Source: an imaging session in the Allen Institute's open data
# Busy between pictures, quiet during drinking: four visual areas of one running mouse

A grey screen ought to be a rest for visual cortex. In this mouse it was not. When a familiar picture vanished, a separate set of excitatory neurons took over, and their activity still revealed which picture it had been more than a second later. In the anteromedial area, such cells outnumbered those that answered the picture itself. The real rest came at another moment. When the mouse stopped to drink, activity fell on average to less than a third of its usual level, although pictures kept flashing before its open eye.

How much these neurons fired therefore depended heavily on what had just been shown and on what the animal was doing. All the measurements below come from one session in one mouse. Results from other work and guesses about mechanism are marked as such.

## The circuit and the task

Primary visual cortex (V1) is the main cortical target of the visual thalamus and feeds a ring of higher areas. Three of them were imaged together with V1: the lateromedial (LM), anterolateral (AL) and anteromedial (AM) areas. LM is usually linked with form, and AL and AM with motion and the guidance of action. Each area was sampled at an upper level, about 170 µm down in layer 2/3, and a deeper one, about 270 µm down, probably near the border with layer 4. Each site was one small patch, so differences between areas may partly reflect which part of the screen it saw.

The 1,022 excitatory neurons carried the calcium indicator GCaMP6f and were imaged about 11 times a second. "Activity" here means the summed size of their calcium events, which mostly reflect bursts of spikes. Events were rare. The median cell had 1.4 a minute, and about 2.5% of cells had one in any given flash cycle.

The mouse, a four-month-old male, watched one of eight natural pictures flash for 250 ms, with 500 ms of grey between flashes. The picture repeated and then changed. Licking at a change earned water, and licking early postponed the change. About one flash in 25 was omitted. The animal knew these pictures from 11 earlier sessions. It ran at about 34 cm/s while waiting and caught 154 of 200 changes, typically licking after 0.31 s. After 46 minutes it quit abruptly and ignored the remaining 74 changes. Five minutes of grey came before and after the task, and a short repeated film ended the session.

## 1. Cells take turns, and AM prefers the gaps

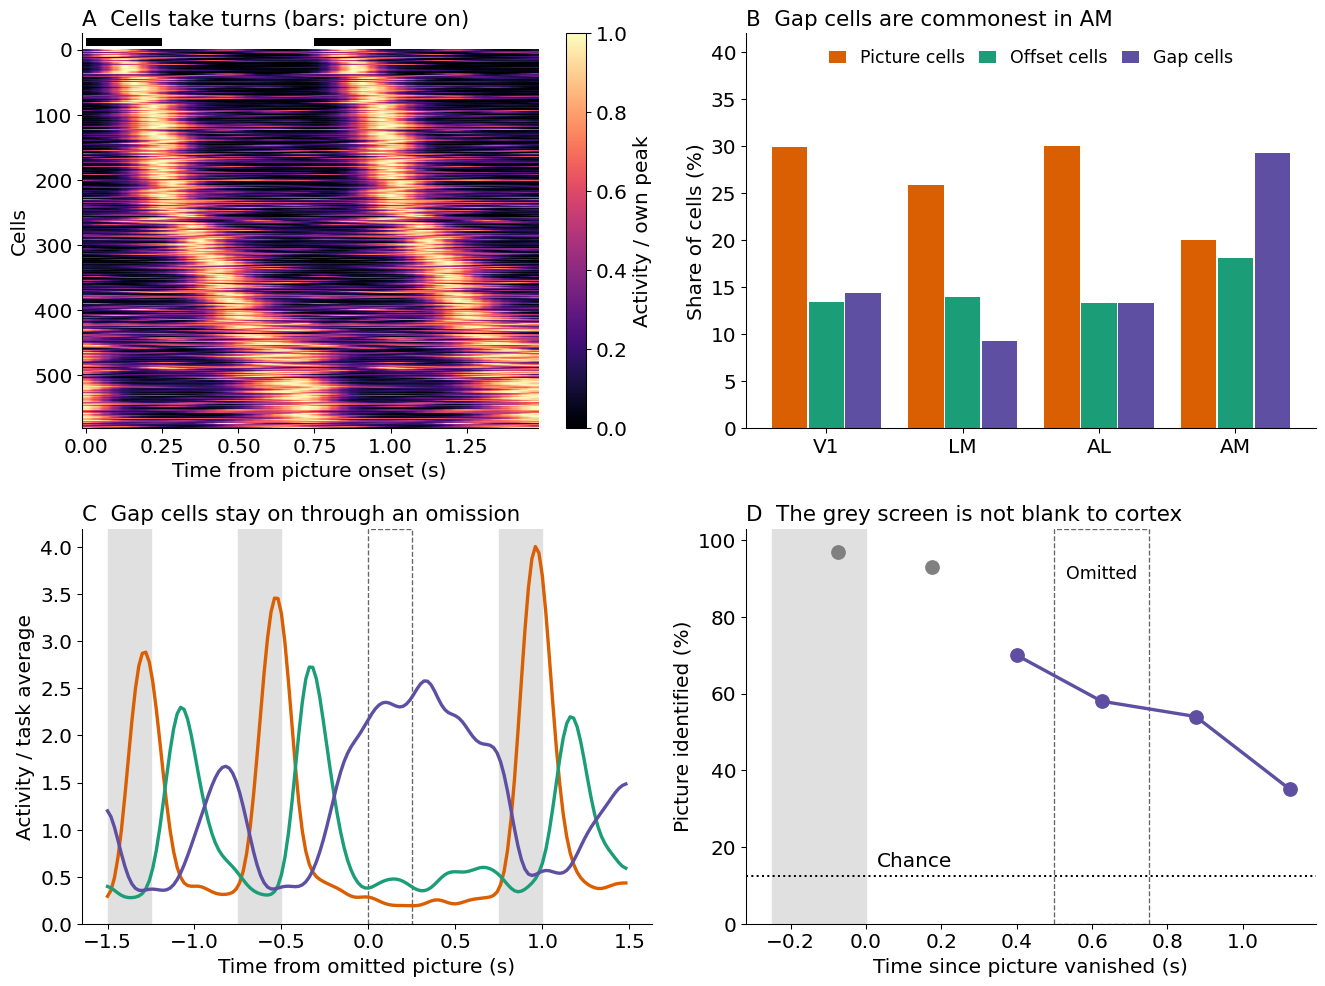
*A: cells ordered by their timing in half the trials and shown in the other half, with the cycle drawn twice. C and D: shading marks pictures and the dashed box marks the omitted one. The purple points in D all use the activity pattern from the end of an ordinary gap.*

In all, 581 cells (57%) followed the rhythm of the repeating picture, and between them they covered the whole cycle. There were 273 "picture cells", which peaked during the flash or just as it ended. Another 148 "offset cells" peaked roughly 70 to 270 ms after it vanished, answering either its end or, slowly, its start. The remaining 160 "gap cells" climbed through the grey and peaked around the time the next picture was due. These groups are divisions of a continuum, but 81% of cells fell in the same group in separate halves of the trials.

Gap cells made up 29% of AM, against 14% of V1, 13% of AL and 9% of LM. Only 20% of AM cells were picture cells. As a result the AM population was about half as active in response to the picture as at the end of the gap, whereas V1 was one and a half times as active.

A rise that peaks when a picture is due looks like anticipation, but a simpler account fits. Each picture cut the gap cells' activity to a fifth, and they then recovered. Together they regained about the level they held when the mouse ran in front of a plain grey screen, although the typical cell overshot that baseline about twofold. When a picture was omitted the group stayed on, at 1.1 to 1.3 times its late-gap level, until a real picture shut it off. The rhythm also persisted, more weakly, when the mouse stood still, so it does not depend on stride.

The probable mechanism is inhibition recruited by the picture, followed by release. Electrical recordings in this task likewise show visual neurons ramping through omissions with no distinct response to the missing picture (Nitzan and Buzsáki, 2025). VIP interneurons, which can free excitatory cells from inhibition, also ramp between familiar pictures (Garrett et al., 2020). That they release the gap cells is a guess.

## 2. Gap cells carry the identity of the vanished picture

Release from inhibition might be expected to carry no detail, but this activity was specific. On trials set aside for testing, the population identified the picture 97% of the time during the flash, where chance is 12.5%. In the last 200 ms of grey it still did so 70% of the time. Omissions extended the test. Accuracy was 58% when the missing picture should have been on, roughly 40 to 55% in the next quarter second depending on the readout, and 35% between 1 and 1.25 s after the last real picture.

This was not the slow afterglow of calcium in picture cells. Late in the gap those cells identified the picture only 24% of the time, while the smaller group of gap cells reached 65%. Running speed, pupil size and eye position together gave 19%. The information now lay in different neurons, and the ranking of areas had changed. AM was among the least informative areas during the flash (61%, against 77% for V1) and the most informative late in the gap (53%, against 45%).

The grey period thus holds a fading, picture-specific trace in ongoing activity. It need not be a memory that the mouse uses. Each picture probably adapts its own set of inputs, perhaps as early as the retina, and leaves its own pattern of rebound, like an afterimage. Because pictures repeated, a trace of the last one also cannot be told apart from an expectation of the next.

## 3. The fastest group of cells lies in AL

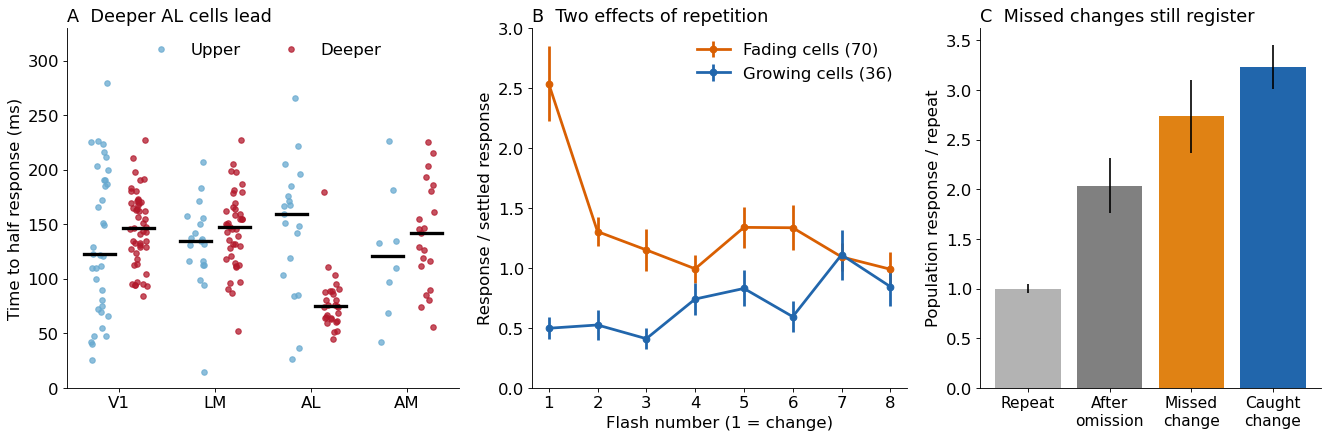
*A: each dot is a picture cell, and bars are medians. B: responses to each cell's preferred picture after unrewarded changes, with standard errors. C: the rise in fluorescence across all cells, with 95% intervals.*

A simple hierarchy would have V1 respond first. Instead, picture cells at the deeper level of AL reached half their response in a median of 75 ms, and 25 of 28 did so within 100 ms. The medians at the other seven sites ranged from 121 to 159 ms. Among the slowest was the upper level of AL itself, which was scanned at the same instant, so a clock error between sites cannot explain that contrast.

The fast cells were also selective, giving a median 82% of their response to a single picture. Cell bodies at this site were unusually large, about 1.5 times the area of those elsewhere.

This does not show that AL receives the signal before V1. Thirteen of 36 upper V1 cells were also faster than 100 ms, and calcium timing reflects how abruptly a cell fires as well as when it starts. AL is known to favour rapidly changing stimuli, and a brief, strong burst at picture onset would fit that preference. The large cell bodies raise another possibility, that this site sampled a different layer or cell class from the other deeper sites.

## 4. Repetition weakens most cells but strengthens some

A changed picture raised population fluorescence 3.2 times as much as a well-repeated one, and evoked 2.1 times the activity in calcium events. Among 106 reliable, selective picture cells, 70 responded more to the change than to repeats on rewarded trials. They were then checked on separate, unrewarded changes through which the mouse kept running. Their first response was 2.1 times their response to the fifth to eighth flashes, and most of the loss occurred by the second flash.

The other 36 cells did the opposite. On the same separate trials their first response was only 0.59 of their later one (95% interval 0.39 to 0.84), and it grew over three to five seconds. The evidence is thinner for this group: 21 cells grew, 10 shrank and 5 did neither. Such cells appeared at all eight sites.

The fading is what depression of picture-specific synapses would produce. Growth could arise if the inhibition onto a cell tires faster than its excitation, although that is a guess.

A pause partly undid the fading. After one omitted flash, the same old picture evoked twice its usual rise in fluorescence and 1.4 times its usual activity, and the mouse was often fooled. It began licking at 38% of those flashes, compared with 7% of ordinary repeats and 1% of the omissions themselves. A network model with depressing synapses makes the same kind of error (Hu et al., 2021). In such a circuit, a rested input looks like a new one.

## 5. Cortex registers the changes that the mouse misses

If the mouse simply licked whenever this response was large, misses should be trials on which it failed. They were not. Missed changes raised fluorescence 2.7 times as much as repeats, and caught changes 3.2 times. Between 80 and 200 ms after onset, before almost any lick, the population separated changes from repeats with a score of 0.95 on caught trials and 0.93 on missed ones (0.5 is chance and 1 is perfect). The same signal barely separated caught from missed changes, scoring 0.59. Nor did the size of the response after an omission predict whether the mouse would be fooled.

The errors depended strongly on the pictures. In the most extreme case, the mouse caught all 25 changes to one picture but only 11 of 25 changes away from it. Changes away from that picture did evoke a smaller response than changes to it, 2.8 against 3.8 times a repeat. Yet the population distinguished both kinds from repeats equally well, scoring 0.93 and 0.94.

These areas therefore supply ample evidence of change, and many misses probably arise in how later circuits weigh that evidence. One guess is that they give some pictures more weight than others, so that a step down from a favoured picture often fails to trigger a lick. The model with depressing synapses makes similarly lopsided errors (Hu et al., 2021), so adaptation itself may contribute.

## 6. Drinking quiets all four areas

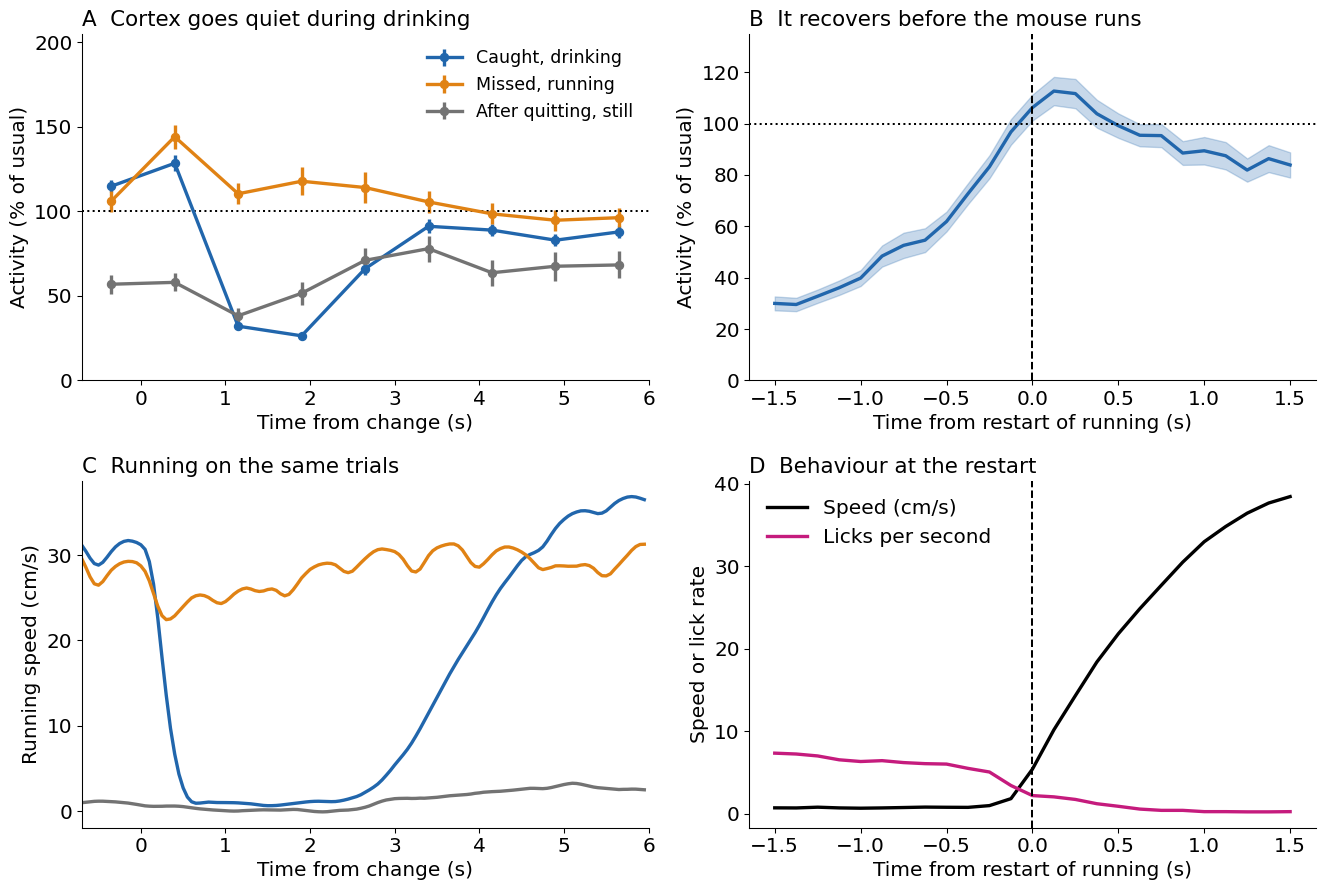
*"Usual" is activity during well-repeated pictures while the mouse worked and was not licking. Each point in A covers one flash cycle. Bars and bands are standard errors.*

After catching a change the mouse halted and licked for about three seconds. Over the next two flashes, activity fell to 29% of usual (95% interval 26 to 32%). V1 fell to 22%, LM to 28% and AL to 21%, while AM kept 53%. After missed changes, when the mouse ran on, the same two flashes evoked 115%, so adaptation to the new picture cannot be the cause.

The lull followed 153 of 154 earned rewards. Of 488 regularly active cells, 80% lost at least half their activity. About ten cells did the reverse, reliably becoming several times more active, and most of them were also active when the mouse simply stood still. Activity patterns taken from running identified the picture on only 56% of these flashes, compared with 96% after misses.

The eye stayed open, and the brain moved less from frame to frame than it did during running. Gap cells, which need no picture on the screen, were silenced too, falling to 15%. Brief unrewarded licks, after which the mouse ran on, left activity over the following two seconds at 98%.

Much of the lull is probably the loss of running. Late in the session, when the mouse stood still without drinking, the same two flashes evoked 45% of usual activity. Drinking went further than standing still in V1 (22% against 60%) but not in AM (53% against 43%). Spontaneous halts without water also gave a milder fall, from 129% to 78%, so reward or drinking probably adds to the effect of stopping.

Cortex recovered before the wheel turned. Activity stood at 30% of usual 1.5 s before running resumed, at 62% half a second before, and at 83% a quarter of a second before. At that last point the wheel was nearly still and the mouse was licking five times a second. The body was probably already stirring, however, because small movements of the brain grew in step with activity and by then exceeded their running level.

The recovery could therefore follow a shift of posture, or a central signal that prepares for locomotion, perhaps through acetylcholine or noradrenaline. Running is known to boost visual responses, although the part played by each type of interneuron is disputed (Pakan et al., 2016). Here that boost appears to be withdrawn and restored with every reward.

## 7. Quitting the task matters less than standing still

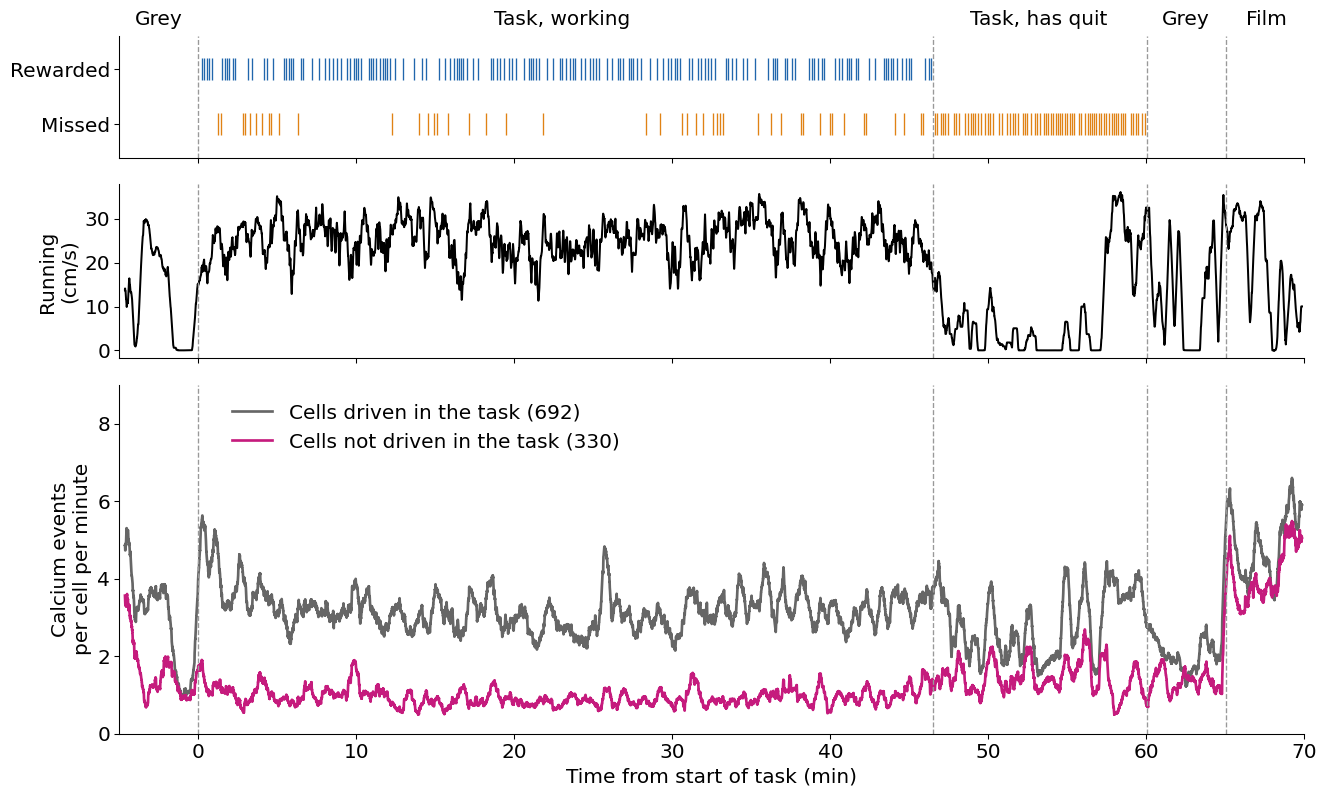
*Outcome of each change, running speed and event rates across the session, the last two smoothed over 20 to 30 s.*

When the mouse quit, it did not become drowsy at once. Its pupil widened by 9% over the next minute, and it then alternated between rest and bouts of running. Having drunk 1.1 ml, it may simply have been sated.

During the late running bouts, with the pupil about a fifth wider than during work, repeated pictures evoked 126% of usual activity. Activity over a whole flash cycle identified the picture 96% of the time, close to the 99% seen during work. During rest, activity was 49% and identification 58%, even though the pupil was on average as wide as it had been during work. Cortex represented the pictures well whenever the mouse ran, whether or not it was using them.

The change response did shrink. Even during running, its rise in fluorescence was only 2.3 times the working repeat response. But it had been sliding while the mouse still worked, from 3.4 in the first quarter of that period to 2.7 in the last, so time may explain the drop as well as lost attention does. The bulk of activity in these cells seems to be set by locomotor state, with engagement in the task adding at most a smaller boost to changes.

## 8. Half of the unresponsive cells answer a film

The familiar pictures added almost no events overall. While the mouse ran, cells averaged 2.7 events a minute in the task and 2.6 on a plain grey screen (3.3 before the task and 2.0 after). The pictures mainly determined which cells fired and when. Activity during repeats was also concentrated: 33 cells supplied half of its summed size, and 138 supplied half of the events.

A third of the population, 330 cells, neither followed the flashes nor responded to changes. The film raised their rate from about 1 to 4.1 events a minute, and the rate of the whole population to 4.9. The jump came as the film began and held when the mouse was still, so neither slow drift nor running explains it. Of these 330 cells, 49% responded at repeatable moments in the film, almost the same share as among cells driven in the task (52%). Silence in the task did not predict silence in the film.

That left 168 cells, 16% of the total, whose events reliably followed nothing shown, although they produced clear calcium transients. They were about a quarter of the cells in LM and upper AL, but only 3% in deeper AL.

The likeliest reason for the film's effect is narrow tuning. Eight still pictures offer few of the features these neurons prefer, while a film offers many, along with motion. Long familiarity is also known to lower responses in this task (Garrett et al., 2020), and this session cannot separate the two causes. In either case, the sparse activity seen during the task understates what the same circuit can do.

